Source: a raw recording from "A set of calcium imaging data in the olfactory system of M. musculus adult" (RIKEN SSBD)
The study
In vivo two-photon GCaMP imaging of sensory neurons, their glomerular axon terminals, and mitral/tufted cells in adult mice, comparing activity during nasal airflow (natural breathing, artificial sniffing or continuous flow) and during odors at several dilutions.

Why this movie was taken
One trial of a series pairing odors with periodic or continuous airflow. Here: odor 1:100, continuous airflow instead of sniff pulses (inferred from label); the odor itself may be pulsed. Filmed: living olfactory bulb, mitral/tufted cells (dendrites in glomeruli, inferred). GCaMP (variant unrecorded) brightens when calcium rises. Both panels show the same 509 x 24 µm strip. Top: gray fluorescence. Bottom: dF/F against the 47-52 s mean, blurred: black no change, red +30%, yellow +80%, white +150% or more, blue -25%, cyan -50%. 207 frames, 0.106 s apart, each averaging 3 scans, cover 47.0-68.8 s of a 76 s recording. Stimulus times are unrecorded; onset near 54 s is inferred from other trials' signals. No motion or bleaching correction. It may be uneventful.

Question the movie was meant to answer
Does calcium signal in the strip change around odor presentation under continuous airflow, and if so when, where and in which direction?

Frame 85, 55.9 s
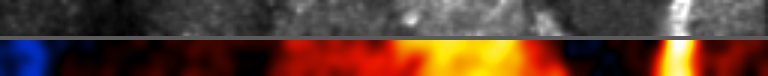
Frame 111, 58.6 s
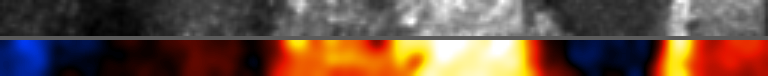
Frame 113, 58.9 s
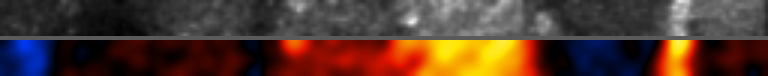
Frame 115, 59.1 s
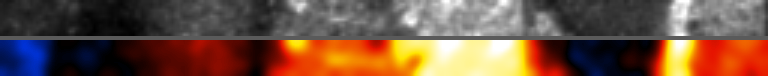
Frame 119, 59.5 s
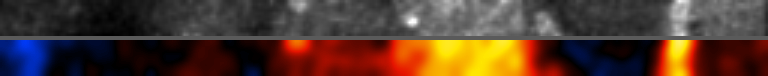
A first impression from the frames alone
Suppression is fast and steady, and does not follow the pulses of the excited tufts. Calcium falls about 15-20% within a few frames of the tufts' excitation and stays there through every trough, returning to about -5% by 62.7 s. If inhibition followed the excited tufts directly, some 0.6 s modulation might be expected. Slow interneurons or receptors could smooth it. Alternatively, tonic firing may already be silenced, so calcium sits at a floor and cannot show pulsed inhibition. The second idea also explains the steady depth. The background lists no suppressed site for this trial.

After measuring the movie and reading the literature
Suppressed glomerulus stays nearly flat while neighbours pulse
In four of four trials with continuous airflow, one patch of the mouse smell centre dimmed during odor and stayed almost flat while its neighbours flashed every 0.6 seconds; why it stayed flat was not tested directly.

Tests that could not be run come first: no inhibition blocker, no sensory-axon recording, no weaker odor and no measurement of the non-spiking level. The cause of this suppression is therefore untested.

What is seen is clear. A glomerulus-like region at the left end dims when odor excites other tufts. In the main movie gray fluorescence falls by about 38%, or 46% above the vessel level; the -16% of the dF/F panel is shallow because the detector offset was kept. The drop repeats in six of six movies and recovers, which argues against bleaching and drift.

In four of four continuous-airflow movies the region is nearly flat while neighbours pulse every 0.60 s. It is not perfectly flat. It deepens by about 8% in main and has a ripple of 0.0022, against 0.080 in the tuft. Pooling makes the ripple credible for ethyl hexanoate (two trials, p = 0.007), but not over all four trials (p = 0.16). Injected into the pixels, release of half the suppression on each pulse would have been found at every phase in four of four movies; a tenth would often be missed. So strong pulsed release is excluded and weak release is not.

Under periodic airflow, neither of two trials is fully flat. The region pulses before odor by 0.07-0.08, so the indicator is fast enough. With Hex this drops to 0.0095; with ethyl hexanoate to 0.033, near the original phase. These pulses are best read as remaining airflow excitation.

The first reader's floor is plausible, at about 50%. For it, ongoing fluctuations collapse in four of four continuous trials, more than dimmer light predicts, and late levels are more alike than a proportional fall would give (CV 0.073 against 0.130). Against it, this advantage disappears over all six trials (0.188 against 0.163) and under tuft normalisation, so I no longer claim a floor for all six. Slow or partial inhibition remains a serious rival at about 35%, and both can act together.

The movie cannot separate lost sensory input from lateral inhibition. The nearest paper opened, PMC8059884, found suppression mostly accompanied by reduced glutamate; PMC6597857 already noted that visible suppression depends on baseline activity. Left as new is only the comparison of one glomerulus across airflow regimes, from what appears to be one mouse. The likely source paper could not be opened and may show it.

Three-scan averaging keeps 95% of a 0.6 s signal. Display rounding, smoothing and stray light could hide or create a ripple near 1%, but not the drop.

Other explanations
1. Slow or summed inhibition, or partial proportional suppression, without a floor: about 35%. FOR: gradual onset (0.32-0.44 s in 5 of 6; 0.12 s in Ehx Per 4, a fit affected by its pulses), slow recovery (50% at 62.5-65.1 s in 5 of 6; faster in Ehx Per 4), and the normalisation results above. A 0.44 s process passes only 21% of a 0.6 s rhythm. AGAINST: loss of fluctuations in 4 of 4. Indicator slowness alone is excluded by the 0.07-0.08 pulses before odor in this region. Full or half release of suppression each cycle is excluded in 4 of 4; weaker release is not. Can coexist with a floor.
2. CAUSE, separate question: lower sensory input (receptor inhibition or presynaptic) versus lateral inhibition. Cannot tell. Input loss: Hex nearly abolishes airflow pulses (1 of 1 Hex periodic trial); PMC8059884 favors input loss. Lateral inhibition: onset moves with tuft onset between trials, and a 129 deg ripple occurs in 2 of 2 ethyl hexanoate continuous trials. Common odor arrival explains the onset equally well, and the Hex ripple has a different phase.
3. Artefact: under 5% for the suppression. Six of six repeats at one site, recovery, no vessel drop, no saturation or zero clipping in the region. The ripple of about 1% could be stray light or compression; not excluded.

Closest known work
Nearest, PMC8059884 (opened in passages, checks series: 23, 24): M/T calcium suppression in mouse glomeruli, 21% of awake glomerulus-odor pairs, nearly always with reduced glutamate input. Same: sustained odor suppression at glomerular level. What is left: the pulsed-odor comparison within one glomerulus across continuous and periodic airflow.
PMC6597857 (opened in passages): detecting suppression with GCaMP6f 'was clearly dependent on baseline activity levels'; this already contains the floor idea as a detection limit. Differs: 0.25 Hz artificial inhalation.
PMC13116878 (opened in passages): spiking- and airflow-driven basal glomerular activity; TTX brings differing baselines to low values. Differs: no odor-driven common level in passages read.
PMC7378796 (opened in passages): sniff-locking and inhibitory M/T responses by electrophysiology and imaging; no calcium floor in passages read.
PMC7335155 (opened in passages): inhibition and antagonism in sensory neurons; different cell type.
PMC11908152 (not opened, abstract): M/T glomeruli with non-monotonic responses.

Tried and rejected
Bleaching, clipping, vessel drop and detector saturation were checked and rejected as causes of the suppression. Sub-regions drop in all four slices, least at the image edge. Permutation, pixel injection, phase-coherent pooling, fiducial normalisation and a fluctuation control were run. The claim of one floor over all six movies is withdrawn: it failed with mean levels and with tuft normalisation. The earlier p10 comparison (CV 0.19 versus 0.08) favored a floor because p10 ignores periodic peaks. Phase values for periodic movies in a check and half-fall times for periodic movies in a check were not used, since differing origins or baseline pulses make them wrong.
PROCESSING: each frame averages 3 scans (gain 0.95 at 0.6 s), so averaging did not erase a 0.6 s rhythm. Smoothing and 8-bit display limit very small ripples. The strip is clipped and one optical plane; out-of-focus light could raise the apparent floor or cancel a small ripple. The excerpt omits 0-47 s and 69-76 s, which does not create the drop.

